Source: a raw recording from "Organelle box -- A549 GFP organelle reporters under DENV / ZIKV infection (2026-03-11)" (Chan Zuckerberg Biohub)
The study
Live human lung adenocarcinoma A549 cells, each well carrying one GFP-tagged organelle marker (six in all), were imaged in 3D every 6 h on a spinning-disk confocal, in two uninfected wells, one Dengue-infected well and one Zika-infected well. The collection allows organelles to be compared between these conditions.

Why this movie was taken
It is one of 9 fields from Zika well D5 with the EDC4 marker; it was not chosen for what it shows. Left: GFP-tagged EDC4, a P-body marker, as a maximum projection that may not span the cells' whole depth, at gamma 0.7 with fixed contrast; the brightest parts can saturate. Right: label-free phase of the same field, one plane. Scale 0.353 µm per pixel. There are 4 frames, at 0, 6, 12 and 18 h after the first. Filming began a few hours after virus was added; exact delay and dose are not given. No channel reports which cells are infected. Cells can move, divide or detach unseen between frames. Bleaching, drift and focus are uncorrected. Fields of one well may overlap and are not independent replicates.

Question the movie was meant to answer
In a Zika-infected well, do the EDC4-GFP signal and the cells' number, shape and phase appearance change over 18 h, or stay the same, and how does this compare with uninfected and Dengue-infected wells?

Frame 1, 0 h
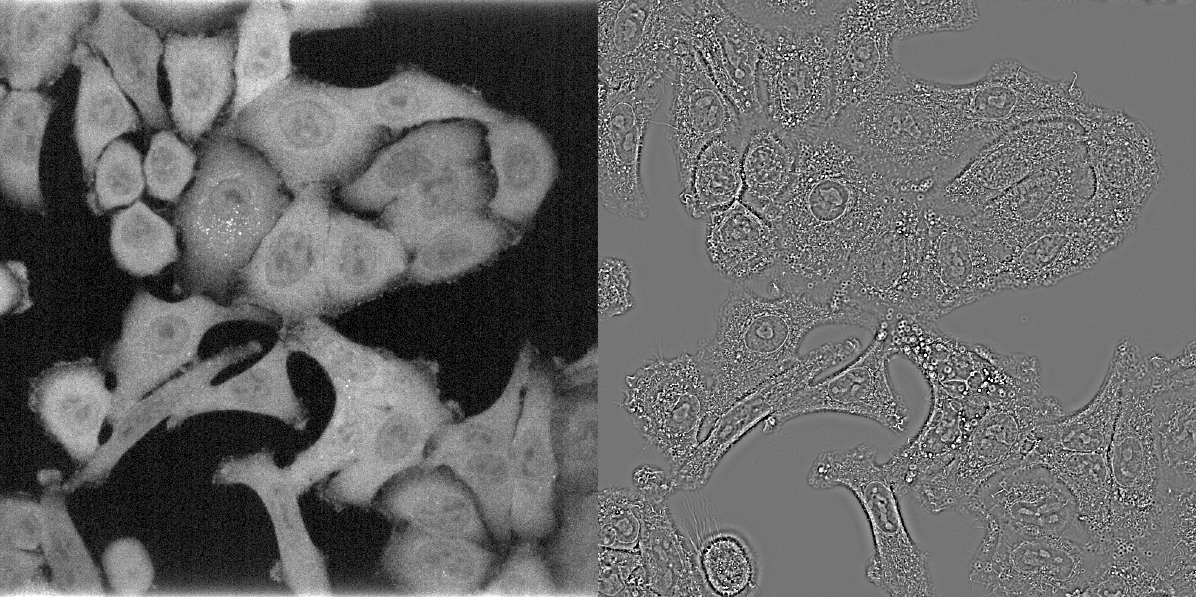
These A549 cells, an epithelial-like lung cancer line, are still attached and mostly well spread, and no obvious field-wide cell damage is visible a few hours after Zika was added. They form islands with bare substrate between them. One rounded cell at the lower edge keeps thin retraction fibres, so it is probably in mitosis, though detachment is possible. In phase, one patch of cells holds many large round bodies, perhaps vacuoles or lipid droplets, which cannot be assigned to infection.

EDC4 is a scaffold of the mRNA-decapping complex. It exchanges between a soluble cytoplasmic pool and P-bodies, condensates that gather repressed mRNA and decay enzymes. Here most EDC4-GFP is diffuse in the cytoplasm and weaker in nuclei, with darker patches that are probably nucleoli. One large cell stands out with dozens of bright puncta clustered beside its nucleus, probably P-bodies or related granules; a few others have only sparse dots. Small P-bodies may be lost in the diffuse signal.

Zika's RNA genome is translated and copied at ER membranes, and other flavivirus studies report P-body loss or diversion of their proteins. The experiment asks whether EDC4 and cell health change similarly here. Infection status is unknown for every cell, including the punctate one, and this frame is not an uninfected baseline.

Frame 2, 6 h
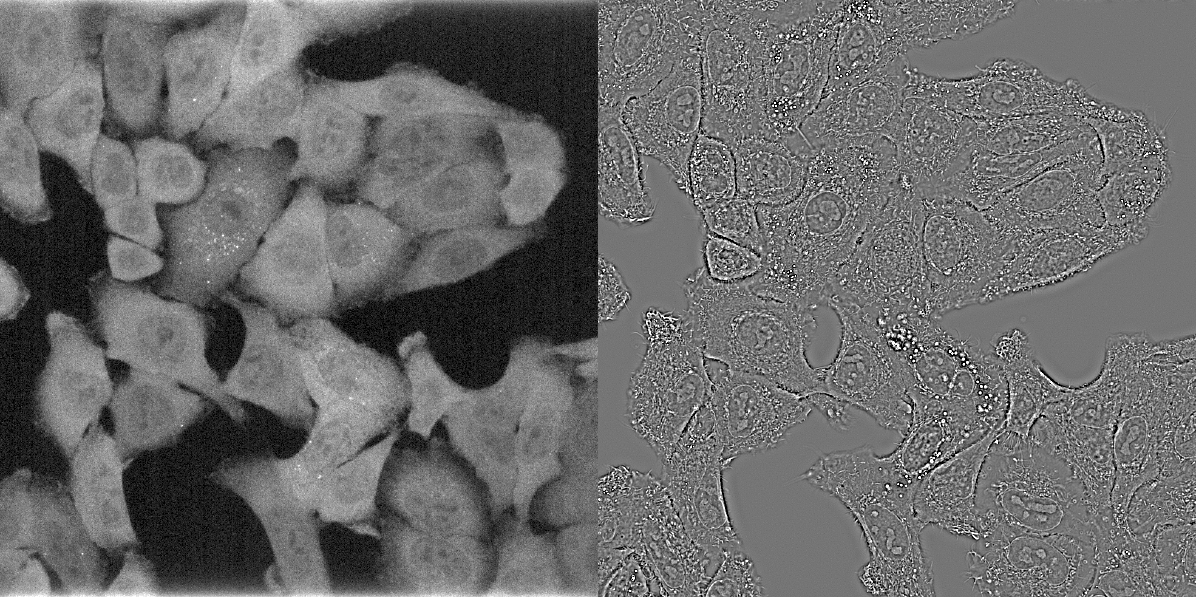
The cells stay attached and keep remodelling their contacts, so this field shows no general collapse after another 6 h. Spread cells change shape and close some gaps, so cells now cover about three-quarters of the field, up from two-thirds, and the elongated cells bridging the middle are replaced by broader ones, consistent with crawling and respreading. Two places that held one cell now appear to hold two smaller neighbours, at the rim of the large island and among the compact cells beside the punctate cell. Division is likely, though unseen migration could contribute. The rounded cell at the lower edge is no longer visible there; it may have divided, respread or detached.

EDC4-GFP remains mostly diffuse. The punctate cell keeps its juxtanuclear cluster, and a nearby cell now shows fine dots beside its nucleus, so these granules, probably P-bodies, are not being lost across the field. Local mRNA-repression changes, focus or cell thickness could explain the new dots. The diffuse signal is about a tenth dimmer, a change small enough for bleaching or thinner, more spread cells. Large round bodies persist in their original patch and stand out in cells at the top of the field too. They open no large holes in the EDC4-GFP, so lipid droplets fit better than big vacuoles. None of this identifies infected cells.

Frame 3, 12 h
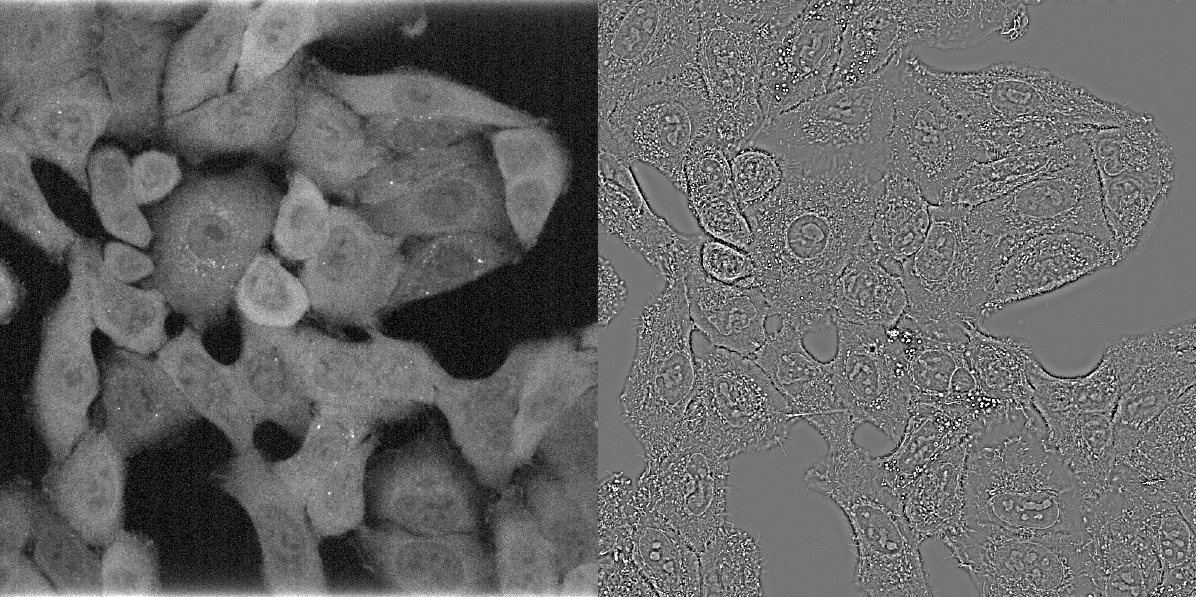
The cells are still probably dividing and knitting the islands together, with no general rounding or detachment 12 h into filming. Beside the punctate cell, two compact cells with intact nuclei now occupy the place of one broad triangular cell. They are probably daughters that have not fully respread, although migration is possible. Their brighter EDC4-GFP need not mean more protein, since less-spread cells are thicker and project more cytoplasm. Below, cells rearrange and extend across bare substrate, joining the two islands more continuously.

Most cells hold less diffuse EDC4-GFP signal: the typical level is now about a quarter below the start, against a tenth or less in two uninfected fields. Bleaching alone is therefore a poor explanation; thinner cells or reduced protein synthesis could contribute.

The punctate cell has become rounder in outline and keeps its juxtanuclear granules, but fewer stand out. Its diffuse signal has also dropped by about a quarter, and the strongest granules keep their contrast against it, so part of this decline is general dimming rather than P-body loss. Dots are now clearer in other cells, including one at the lower edge of the large island and one at upper left, so granule change is cell-specific. Variation in repressed mRNA could produce this without infection. The large round bodies persist in the original patch and in cells at the top of the field.

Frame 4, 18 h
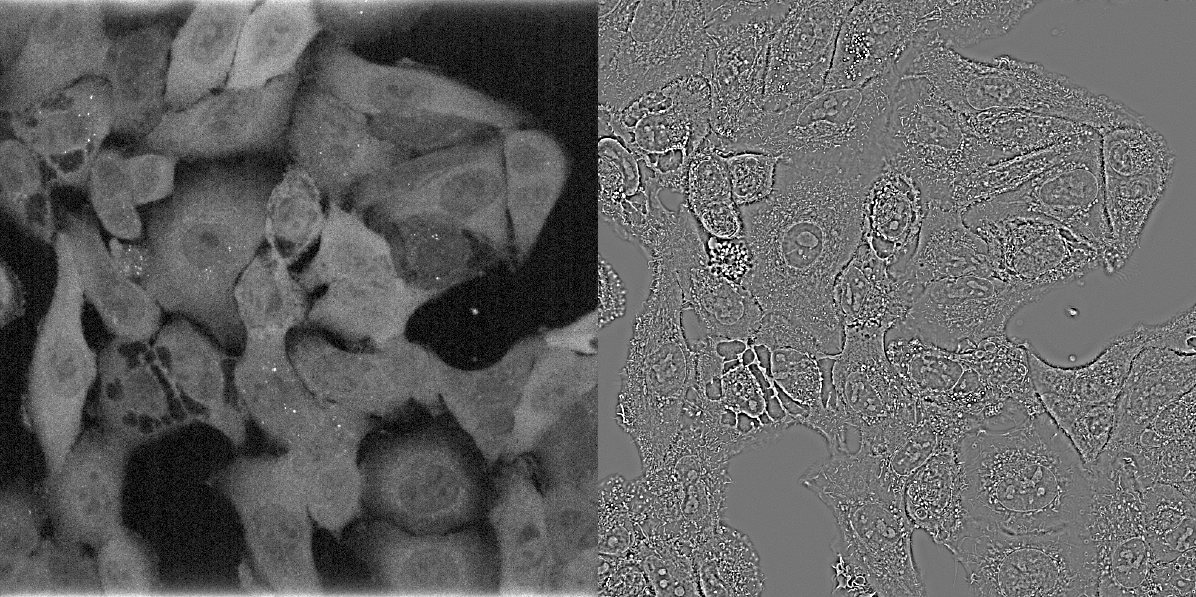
Several cells now show abrupt cytoplasmic damage, the first clear departure from steady growth. Large, smooth-edged spaces excluding EDC4-GFP open around the nucleus and along the borders of cells below the punctate cell and at upper left, and a dark crescent opens beside the nucleus of the dotted cell at the lower edge of the large island. Those encircling nuclei are probably vacuoles; those along borders could be gaps left by retracting cells. One of the two compact cells also gains a dark pocket beside its nucleus. Elsewhere, Zika swells ER-derived membranes into vacuoles before a paraptosis-like death (PMC6971992), so infection is a plausible cause, but stress could do this too. Similar spaces appear at 18 h in another Zika field and in a Dengue field, but not in two uninfected fields.

A small compact cell left of the punctate cell has collapsed into a granular, blebbed remnant with bright EDC4-GFP specks, probably dying. Most neighbours remain spread.

Diffuse EDC4-GFP is now more than a third below its starting level, well beyond the roughly one-tenth loss in the uninfected fields. The punctate cell keeps only a few bright granules and has no large vacuoles. Three of the damaged cells already carried EDC4 dots at 12 h, but other dotted cells are intact, so neither losing nor gaining granules predicts vacuolation here.

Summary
EDC4 scaffolds mRNA decapping and exchanges between a soluble cytoplasmic pool and P-bodies. In most of these A549 cells it stayed diffuse throughout, with sparse dots in some, while the diffuse signal fell by more than a third over 18 h. From 0 to 12 h the cells remained attached, changed shape and closed gaps; pairs of smaller cells replaced single cells at 6 and 12 h, probably by division. One large cell held dozens of juxtanuclear granules at 0 and 6 h, fewer conspicuous ones at 12 h and only a few bright ones at 18 h, while dots appeared or persisted in other cells.

By 18 h, a minority of cells had large spaces excluding EDC4-GFP around nuclei or along borders, and one small cell had collapsed into a probably dying, granular remnant. Zika replicates at the ER, and elsewhere it causes ER-derived vacuolation and paraptosis-like death (PMC6971992). Infection could therefore explain this late damage, but no cell's infection status is known, and stress or retraction could contribute.

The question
Within this field, number, shape and signal change: probable divisions and rearrangement at 6 and 12 h, steady dimming of diffuse EDC4-GFP, then vacuole-like spaces and one probable death at 18 h, seen in both EDC4-GFP and phase. There is no shared loss or gain of puncta; one cell's bright granules decline, partly because the whole cell dims, while others keep dots. In two uninfected fields cells also spread and filled gaps, but the typical signal fell only about a tenth and no comparable spaces opened by 18 h. A Dengue field kept its brightness yet had a cell with similar spaces at 18 h, as did another Zika field. Granule-rich cells occur in an uninfected field too, so they do not mark infection. The large round bodies seen from 0 h also occur in an uninfected well. Damage at 18 h is thus associated with the virus-treated wells in this small sample, but cannot be attributed to Zika, because infected cells are unmarked and few fields were compared.

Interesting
1. Severe vacuolation is confined to scattered cells and appears between 12 and 18 h, beside neighbours that look healthy. Its presence in Zika and Dengue fields but not in two uninfected ones fits asynchronous flavivirus infection, though cells may differ in stress tolerance. The patchiness is clear, the cause uncertain. Image more often with an ER-membrane marker, and stain afterwards for viral envelope protein.

2. Diffuse EDC4-GFP falls about 37% here, against 10–12% in two uninfected fields, so bleaching alone is unlikely if illumination was equal. Zika and Dengue repress host translation (PMC5225315), which could let the pool run down, but two other Zika fields dimmed only about 12% and 21% and the Dengue field not at all, so thinner cells or local differences may contribute. Confidence in the dimming is high, in its cause low. Measure GFP per cell with a volume dye and nascent-protein labelling.

3. The granule-rich cell loses most of its bright puncta yet stays broad, with an intact nucleus, while three cells damaged at 18 h already carried dots at 12 h. P-bodies may dissolve or form as mRNA repression changes, or through viral action; confidence is low from so few cells. Co-image DDX6 or DCP1A through full depth, then stain for viral RNA.

